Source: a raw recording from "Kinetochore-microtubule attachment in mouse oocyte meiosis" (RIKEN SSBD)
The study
The authors ask how the attachment of microtubules to kinetochores (the chromosome sites they bind) is regulated in time and space during meiosis I in mouse oocytes, considering Aurora B/C kinases and the phosphatase PP2A.

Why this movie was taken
It is one of several recordings of oocytes expressing different PP2A regulatory subunits (B55, B56 or PR72), apparently to compare where they are found. Here the subunit is B55 (known from the folder name), fused to three mEGFPs. No drug or other treatment is recorded. Left: confocal fluorescence, a maximum projection of 17 planes 1.5 µm apart; green is the fusion, magenta is H2B-mCherry (chromosomes). Right: transmitted light, middle plane only. There is no separate kinetochore marker. Field 30 µm, 0.068 µm per pixel; 57 frames about 15 min apart, 0 to 839.2 min; one is missing and black. The stage at time 0 is not recorded. Whole-field jumps are probably re-centring. Images are smoothed, gamma 0.8, with contrast fixed for this movie alone, so brightness cannot be compared between movies and weak signal may be background. Bleaching is uncorrected; projection hides depth.

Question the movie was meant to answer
Where is the B55 fusion relative to the chromosomes, and does this change over time?

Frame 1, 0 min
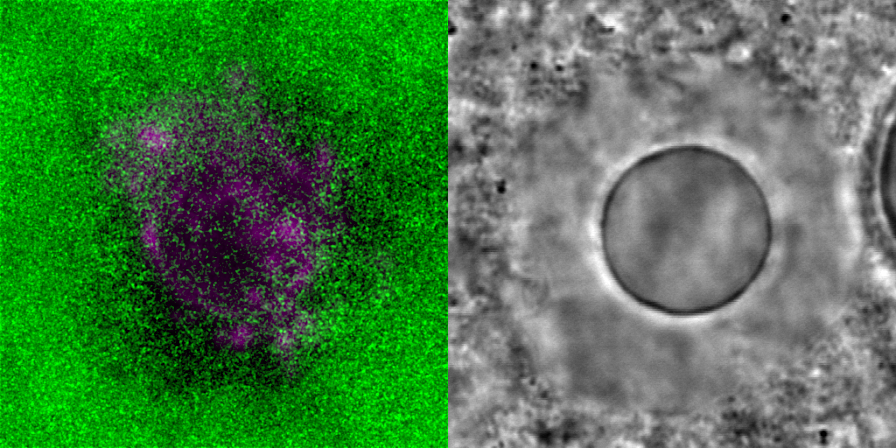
The mouse oocyte is still at the germinal vesicle stage, in or just leaving prophase I arrest: transmitted light shows a clear, organelle-poor nucleus within granular cytoplasm, holding one smooth nucleolus about 11 µm across. Chromatin has not condensed into separate bivalents. H2B-mCherry instead forms diffuse patches, several along the nucleolar edge, as is common in fully grown oocytes, though the projection blurs whether they make a complete rim.

In such oocytes, low Cdk1 activity maintains arrest; the intact envelope alone does not show whether Cdk1 has begun to rise. When it does, the nuclear envelope breaks down, chromosomes condense, a spindle assembles without centrioles, and kinetochores gradually gain stable microtubule attachments before homologues separate and a polar body forms. Aurora B/C phosphorylation destabilises attachments; PP2A can oppose it, with its regulatory subunit helping to set location and substrates. B56 is the subunit known at the inner centromere and kinetochore in mouse oocytes (PMC12357305), while B55 is better known for opposing Cdk1 phosphorylation, so this recording asks whether B55 approaches the chromosomes at all.

For now, the B55 fusion is mainly cytoplasmic and depleted from the nucleus, probably because the envelope limits entry of this large fusion. The faint speckle over the nucleus could be noise or cytoplasm above and below it, so it does not show chromatin binding.

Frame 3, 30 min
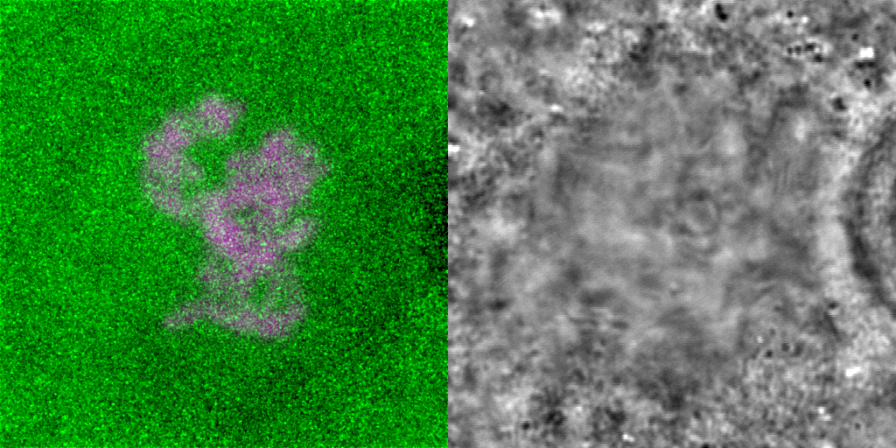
The oocyte has resumed meiosis: its nuclear envelope broke down between 15 and 30 min. At 15 min the nucleolus was still present, though its edge had lost contrast, and the B55 fusion was still depleted from the nucleus. By 30 min the nucleolus has dispersed and the fusion fills the former nuclear space. This supports the envelope as the reason for the earlier depletion, by blocking entry or maintaining export. The large granules have not yet moved in, so the soluble fusion mixes faster than organelles do.

Rising Cdk1 activity probably drives this, with lamin and nucleoporin phosphorylation opening the envelope. In other work, Greatwall and ENSA/ARPP19 inhibit PP2A-B55 at this transition, but location alone cannot show its activity.

The chromatin has gathered into denser, connected clumps, without resolvable bivalents. The B55 fusion overlaps them but shows no clear enrichment or kinetochore-like foci; cytoplasm above and below could account for the overlap.

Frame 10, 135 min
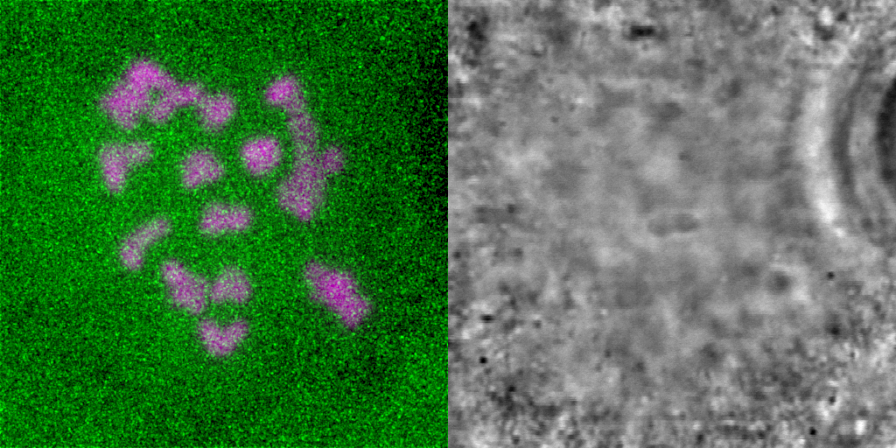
Over these 105 minutes the chromosomes condense and separate from one another. By 45 min the connected clumps have become rod-like masses. At 60 min bivalents are peeling away from a central tangle, and between 60 and 90 min most of that tangle opens into compact bodies. They then spread over roughly 20 µm, and by 135 min many lie toward the outside with a few still inside. Some still touch or overlap in projection, so all 20 bivalents cannot be counted.

Condensin probably drives the compaction. In other mouse oocytes, an early microtubule mass carries chromosomes outward into a prometaphase belt; that may be starting here, but no microtubule marker confirms it, and no metaphase plate has formed.

The B55 fusion surrounds the chromosomes without marking them or forming kinetochore-like foci. Its slightly stronger signal in the central area probably reflects granule-poor cytoplasm, where organelles exclude less soluble protein. The overall dimming could be bleaching.

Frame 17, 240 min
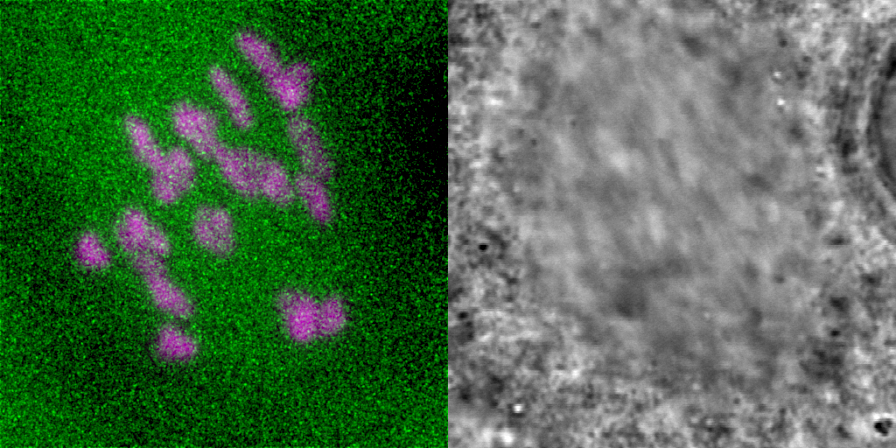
The oocyte has probably organised a bipolar spindle that is now stretching its bivalents. Through 180 min the bivalents change places and point in many directions. By 225 min several are elongated, and by 240 min many rods lie nearly parallel. Transmitted light now shows faint streaks along the same axis in the granule-poor zone, probably spindle fibres, which strengthens the case for microtubules doing the moving. Poleward pull on homologues still joined by chiasmata would explain the stretching, though kinetochore attachments are not visible here.

The bivalents have not congressed to a plate. They are spread across a broad region, with one pair or cluster apart from the rest. In other mouse oocytes, stable attachments build up over hours while Aurora B/C corrects errors.

The B55 fusion still forms no foci on the bivalents, even as they come under probable tension. Its stronger signal in the granule-poor zone fits organelle exclusion, but weak spindle association cannot be ruled out.

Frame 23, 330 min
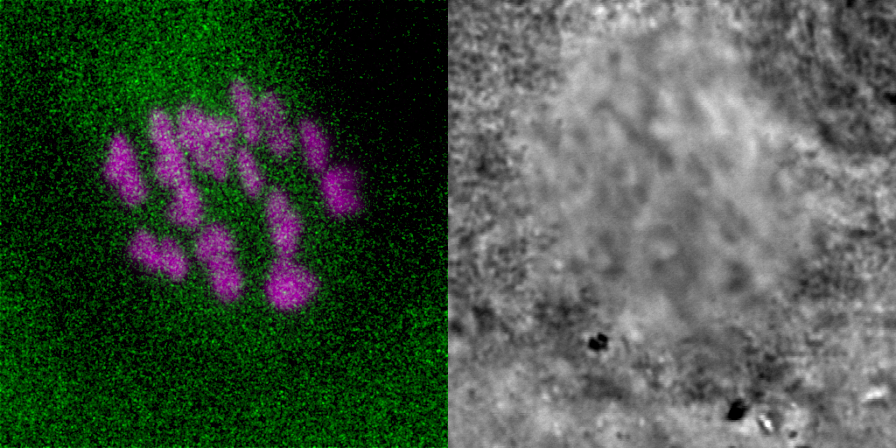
The spindle is gathering its bivalents toward its middle, though one goes outward before it comes in. The isolated pair or cluster closes a gap of about 4 µm to its neighbours between 240 and 255-270 min, and one outlier joins at the same end by about 300-315 min. At the opposite end a bivalent draws away until it is about 3 µm clear of the group at 285 min, then turns back and joins by 330 min. Along the bivalents' shared axis the group therefore lengthens to about 23-24 µm at 285 min and then shortens to 16 µm, while its width stays near 17 µm. This is congression, but without a tight plate yet.

The bivalents stay roughly parallel, consistent with sustained bipolar pull. The outward and then inward path suggests that one pole briefly held that bivalent until Aurora B/C-dependent correction or motor transport brought it back, but attachments are not visible.

The B55 fusion still forms no chromosomal foci. Its overlap with bivalents follows the surrounding cytoplasm: chromosomes toward the large round inclusion, probably an oil droplet left by microinjection, carry least. That local shadow, and the overall dimming, probably reflect exclusion, depth or bleaching rather than regulated B55 loss.

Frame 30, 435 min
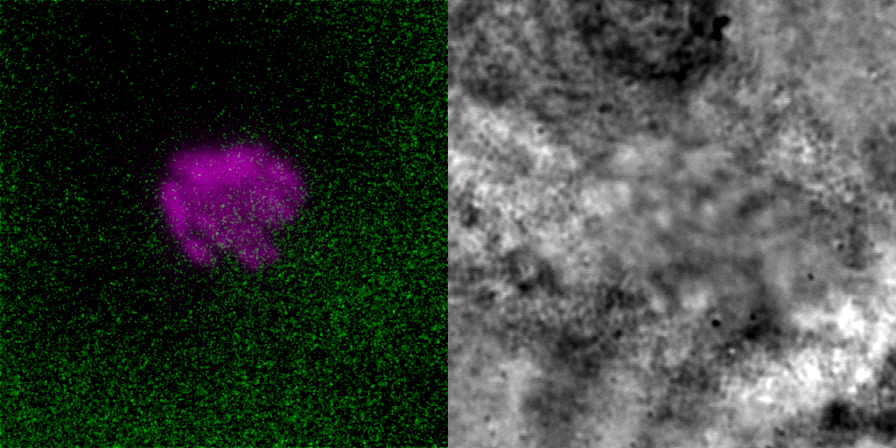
The oocyte has probably entered anaphase I between 405 and 420 min, though neither a second chromosome set nor a polar body is visible yet. Until 390 min congression stalls: the bivalents stay parallel but occupy about 15-16 µm without forming a tight plate. By 405 min they are longer rods on one shared axis, matched by clear fibres in transmitted light, as expected if bipolar pull on chiasma-linked homologues is near its strongest.

By 420 min smaller, rounder bodies form a rosette about 12 µm across, and the H2B-mCherry signal of the group in view has fallen by about 45%; by 435 min it is one mass of about 9-10 µm with a little under half the 405 min signal. Separase cleavage of arm cohesin after APC/C activation could release one homologue set, which then clusters at its pole. An end-on view of a rotated spindle could make a rosette too, but it cannot easily explain the compact mass: in another recorded oocyte whose rods turned end-on before anaphase the chromatin signal fell only about a fifth. Losing half the chromatin from view therefore favours separation.

The B55 fusion is stronger beyond both ends of the chromosome group at 405 min, matching granule-poor cytoplasm. It marks no chromosomal foci before or after the change, and its weak signal at 435 min is not evidence of regulated loss.

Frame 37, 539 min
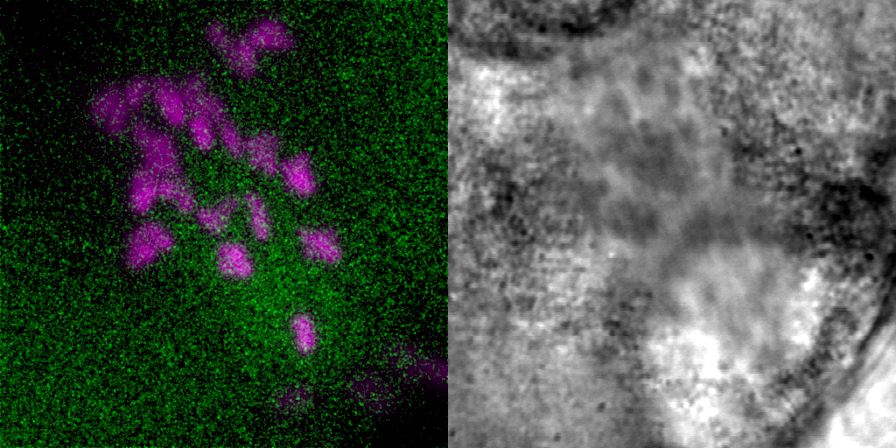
The oocyte has probably completed homologue separation and entered prometaphase II, with its retained chromosomes individualising again without a nucleus forming. Until 480 min they stay packed in a curved mass about 9-10 µm long; at 495 min this opens, with arms and bodies projecting from its edge, by 510 min it has broken into short bodies, and by 539 min they spread over roughly 20 µm. A fainter chromatin group, just entering view at 495 min and plain near the cell margin by 525 min, is probably the partner set in a polar body, which further supports anaphase I, though no cleavage furrow or complete polar-body outline is visible.

The scattered bodies are probably dyads being moved by a reassembling spindle, since streaks appear in the granule-poor zone by 539 min. Such wide scatter could also reflect poor spindle organisation.

The B55 fusion is again strongest in that zone, so its weak signal at 435-480 min was probably local shading by the large inclusion or depth. It still forms no chromosomal foci; exclusion of organelles explains the enrichment as well as spindle binding would.

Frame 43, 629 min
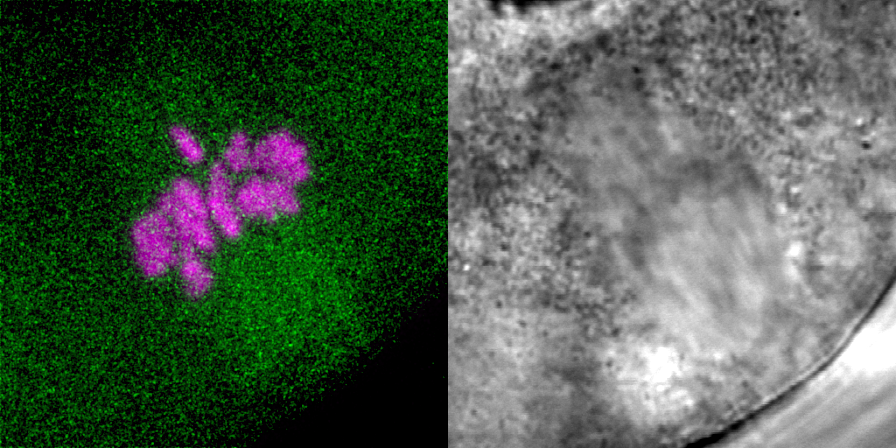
The oocyte has probably built a bipolar meiosis II spindle that has gathered its dyads into a loose metaphase plate. Most scattered chromosomes come together by 554 min, and the two stragglers on the cortex-facing side join by 569 min, giving a band about 13 µm long. After that the dyads mainly rearrange: one off the band at 584 min has joined by 599 min, while another stands apart on the opposite side at 629 min. This suggests attachments or forces are still adjusting. Fibres on the cortex-facing side run roughly across the band, as expected for a spindle.

This rapid gathering weakens the idea that the 539 min scatter reflected lasting spindle failure. The second chromatin group stays near the cell edge until 614 min, further supporting completed homologue separation; its absence at 629 min is probably displacement from view.

The B55 fusion is strongest in the cortex-facing granule-poor half-spindle and forms no chromosomal foci even at the plate. The weaker opposite side may reflect depth, so this asymmetry does not show polarised recruitment.

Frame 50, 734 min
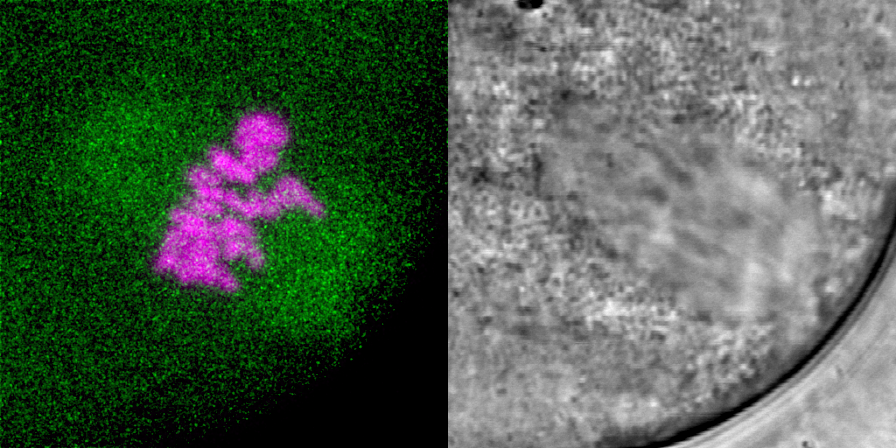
The oocyte holds a bipolar spindle at probable metaphase II, tightening the plate while individual dyads still wander. At 644-659 min the band is loose, with two bodies off its inner side and others displaced toward the cortex. By 689 min these have gathered into a narrower band. One inner body stands apart at 704 min and has moved back toward the band by 719 min, and at 734 min another extends cortexward. Continuing correction of attachments or uneven pull could cause this.

No two sets separate in 105 min, as expected if Emi2 is holding APC/C inactive in metaphase II arrest. However, the spindle fibres run toward the cortex, whereas arrested mouse metaphase II spindles lie close and parallel to it (PMC8448345). The spindle may not have finished orienting; a prolonged meiosis I is unlikely after the chromatin in view halved and a second set appeared.

The B55 fusion now fills both granule-poor half-spindle regions, supporting depth as the cause of the earlier asymmetry. Between them its signal dips by roughly 25-40% along the plate, so the chromosomes do not gather it and probably take up space it cannot enter. It forms no chromosomal foci.

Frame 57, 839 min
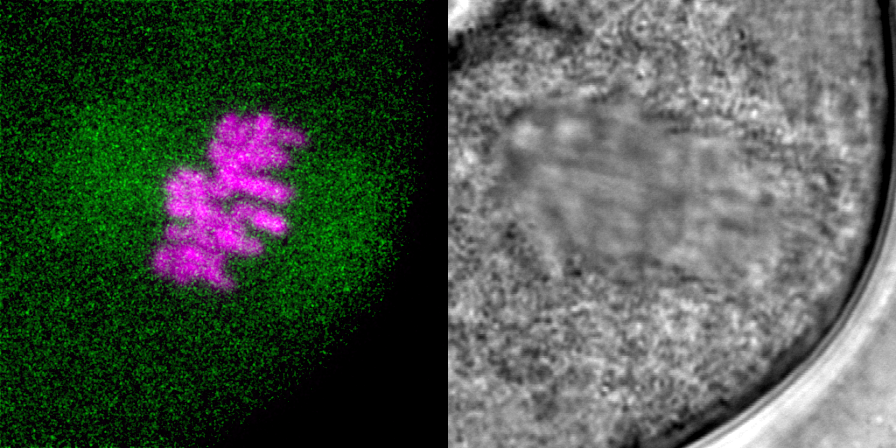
The oocyte keeps its chromosomes on a bipolar spindle without separating them, and the plate alternates between tight and loose. The protruding body draws back between 734 and 749 min, another extends cortexward at 764 min, and by 779-809 min the band is at its tidiest, about 4-6 µm across. By 839 min it is stepped and roughly 6-7 µm across, with parallel rods pointing along the fibres. Probably all are under bipolar pull but not fully balanced.

No segregation in this interval still fits metaphase II arrest. The rods are probably dyads with splayed arms; stretched bivalents look similar, but the earlier loss of half the chromatin argues against them. The spindle still points toward the cortex, so it has not settled parallel to it; granules now fill more of the gap at its outer end, perhaps from slight retreat or tilt.

The B55 fusion remains in both granule-poor half-spindles, and its signal falls by about 40-50% along the tight plate between them, without chromosomal foci. The chromosomes thus appear as a gap in the B55 pool, most simply because dense chromatin excludes it. After envelope breakdown, its visible changes followed cytoplasmic organisation; a weak or brief kinetochore pool could still escape detection.

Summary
Meiosis moves chromosomes by linking them to a spindle that forms once the nuclear envelope has opened. This oocyte began at the germinal vesicle stage, with an intact nucleus and the B55 fusion largely excluded. The envelope broke down between 15 and 30 min, probably through rising Cdk1 activity, and the fusion mixed into the nuclear space. Chromosomes condensed, separated from one another and spread by 135 min. By 240 min parallel, stretched bivalents suggested a bipolar spindle; one bivalent strayed outward until 285 min before joining by 330 min, though no tight plate formed.

Between 405 and 420 min the bivalents gave way to a rosette, then a compact mass, and about half the chromatin signal left view, probably anaphase I. From 495 min the retained chromosomes individualised without forming a nucleus, and a second chromatin group near the cell margin supported segregation. A new plate gathered by about 569 min and did not separate through 839 min, consistent with metaphase II arrest. No polar-body outline is resolved, but prolonged meiosis I is unlikely.

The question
The movie answers most of it. The B55 fusion lies around the chromosomes, and its distribution changes, but it never visibly concentrates on them. It is depleted from the nucleus at 0 min, fills the nuclear space by 30 min and surrounds the bivalents without foci at 135 min. At 435 min the compact chromosome mass also lacks foci, although local signal is weak. At 629 min the fusion is strongest in the cortex-facing half-spindle region, and by 689-839 min it fills both, with the chromosome plate as a dimmer gap between them. The three other B55 oocytes in the dataset also lack clear kinetochore foci, while one of two B56 oocytes shows several at the chromosomes in meiosis I, so this kind of recording can reveal such a pool. A weak or brief B55 pool could still be missed without a kinetochore marker. Localisation does not report PP2A-B55 activity, which in sea star oocytes returns at the meiosis I-II transition (PMC8370769).

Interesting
1. The B55 fusion is enriched in this oocyte's granule-poor spindle region. Organelle exclusion could explain this, as could weak microtubule binding; I favour exclusion, but with low confidence. A second B55 oocyte shows similar enrichment, yet in a third the meiosis I spindle region is dimmer than its surroundings, so expression level, depth or shading by injection droplets may contribute. Compare it with inert triple mEGFP, measure FRAP, and depolymerise microtubules.

2. The intact nucleus keeps most of the fusion out, here and in the other three B55 oocytes. This could separate B55 from nuclear Cdk1 substrates until envelope breakdown. Depletion is clear, but its role is uncertain and tag size may cause it. Stain endogenous B55, block export with leptomycin B, or add a nuclear localisation signal and time breakdown.

3. The final spindle points toward the cortex, and its plate alternately tightens and loosens, whereas arrested mouse metaphase II spindles lie parallel to the cortex (PMC8448345). This could mean incomplete spindle rotation and uneven attachment. The orientation is clear in the plane seen, but the cause is not; B55 overexpression or imaging stress could contribute. Track kinetochores, tubulin and actin in 3D with uninjected and triple-mEGFP controls, and use chromosome spreads to confirm dyads.

